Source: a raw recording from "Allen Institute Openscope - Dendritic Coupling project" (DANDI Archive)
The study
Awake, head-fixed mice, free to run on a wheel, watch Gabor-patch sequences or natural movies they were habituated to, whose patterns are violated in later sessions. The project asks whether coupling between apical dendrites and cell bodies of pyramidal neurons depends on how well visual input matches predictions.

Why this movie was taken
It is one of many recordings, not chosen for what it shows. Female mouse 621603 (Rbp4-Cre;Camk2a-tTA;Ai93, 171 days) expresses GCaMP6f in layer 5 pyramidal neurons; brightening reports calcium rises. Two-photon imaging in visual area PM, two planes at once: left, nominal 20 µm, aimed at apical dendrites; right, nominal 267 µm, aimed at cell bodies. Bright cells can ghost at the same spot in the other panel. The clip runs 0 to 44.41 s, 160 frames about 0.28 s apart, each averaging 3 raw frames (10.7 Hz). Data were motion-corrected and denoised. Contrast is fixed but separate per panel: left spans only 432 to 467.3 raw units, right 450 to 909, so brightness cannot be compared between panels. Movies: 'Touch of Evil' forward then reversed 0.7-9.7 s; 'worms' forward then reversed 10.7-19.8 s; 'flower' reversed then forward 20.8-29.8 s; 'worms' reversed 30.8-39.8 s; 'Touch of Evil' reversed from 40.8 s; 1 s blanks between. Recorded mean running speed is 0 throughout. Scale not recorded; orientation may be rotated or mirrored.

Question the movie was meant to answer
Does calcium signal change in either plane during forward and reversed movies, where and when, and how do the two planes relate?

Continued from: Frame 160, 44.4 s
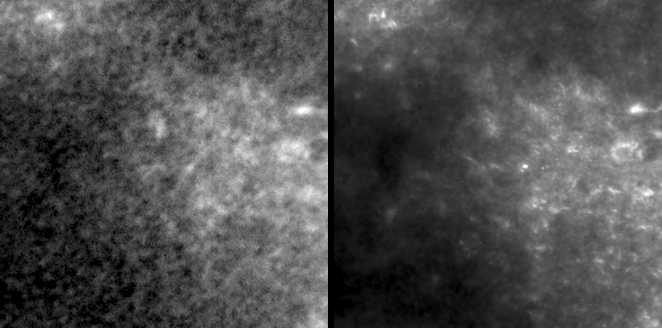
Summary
Layer 5 pyramidal neurons combine basal input near the cell body with feedback reaching the apical tuft. GCaMP6f reports calcium entering either compartment during spikes or dendritic events. Here the deeper plane showed brief rises in single processes or compact bodies, typically about half a second wide at half height and nearly all under about a second. The diffuse neuropil showed only small, slow drifts, mostly shared with the dim side of the field. Larger bursts included:
- a process low in the neuropil and one at its upper edge at 0.8 s;
- an inner-edge body, saturated by 11.7 s and recovering by 13.4 s;
- a mid-neuropil structure at 20.9 to 21.2 s;
- one side of the ring-like cluster at 23.2 s;
- a second inner-edge body at 30.2 to 30.4 s;
- a structure below the ring at 36.9 to 37.7 s;
- an inner-edge process at 41.9 to 42.2 s.

Several structures rose together near 0.8, 20.4, 30.2 and 33.5 s. Superficial changes were weak and slow, and mostly matched deep structures in position. With running recorded as zero, locomotion is an unlikely cause, but other arousal changes were not measured here.

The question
The movie answers this partly. Deep calcium clearly changed during forward movies (0.8 s, 'Touch of Evil'; 11.7 s, 'worms'; 27.4 s, 'flower') and reversed ones (23.2, 33.5, 36.9 and 41.9 s), and also around blanks (20.4 and 30.2 s). The changes were local and scattered, mostly in the neuropil and its inner edge. New rises were about equally frequent in forward and reversed stretches, near 1.8 per second. They looked more frequent in the blanks, but those total under five seconds and the excess is borderline. With so few presentations and half-clip switches only inferred, no direction preference or reversal response can be claimed.

The relation between planes cannot be tested here. The mean superficial image is nearly a copy of the deep one (spatial correlation 0.99), at about 8% of its strength. Superficial patches form plateaus running from roughly 2.8 s before to 2.8 s after deep bursts at the same spot, as at 11.7, 30.4 and 33.5 s. A deep ghost smoothed in time by denoising explains both features. No local superficial rise stood out beyond noise once this was allowed for. In two other sessions of this mouse the superficial plane was brighter and showed dense neuropil and vessel shadows that are missing here, so tuft signal probably failed to reach the detector in this recording. In mouse V1, almost all tuft events also appear at the soma, while about 40% of somatic events fade before the tuft [PMC6974354]; nothing here supports or contradicts that for PM.

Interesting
1. Separate deep structures rose together near 0.8, 20.4, 30.2 and 33.5 s, then decayed at different rates. This could mean shared input, an arousal fluctuation, branches of one neuron, or chance. The largest grouping, six rises within 0.8 s, is no bigger than random timing often gives, although rises across the whole clip are slightly more clumped than random. Confidence in any real coordination is low. Longer recordings with pupil size, and branches traced in a volume scan, would test it.

2. At 23.2 s only one side of the ring-like cluster saturated, while the rest kept its usual outline; at 0.6 and 30.2 s only the lower rim brightened. A single cell body would be expected to fill more evenly, so the ring is more likely several separate processes, or a cell body with active neighbours touching it. The asymmetry is clear; its cause is uncertain. Pixel-wise correlations in raw data and high-resolution z-stacks would help.

3. The deep plane, though aimed at cell bodies, shows mostly fine processes. In V1 of the same mouse line, layer 5 somata were imaged at 375 µm even with the brain slightly compressed [PMC10192216], deeper than the 267 µm here, so many bursts may come from trunks or oblique dendrites. Confidence is moderate, because depth is nominal, the area differs and there is no scale. A structural stack down to the somata, with simultaneous recording there, would test it.

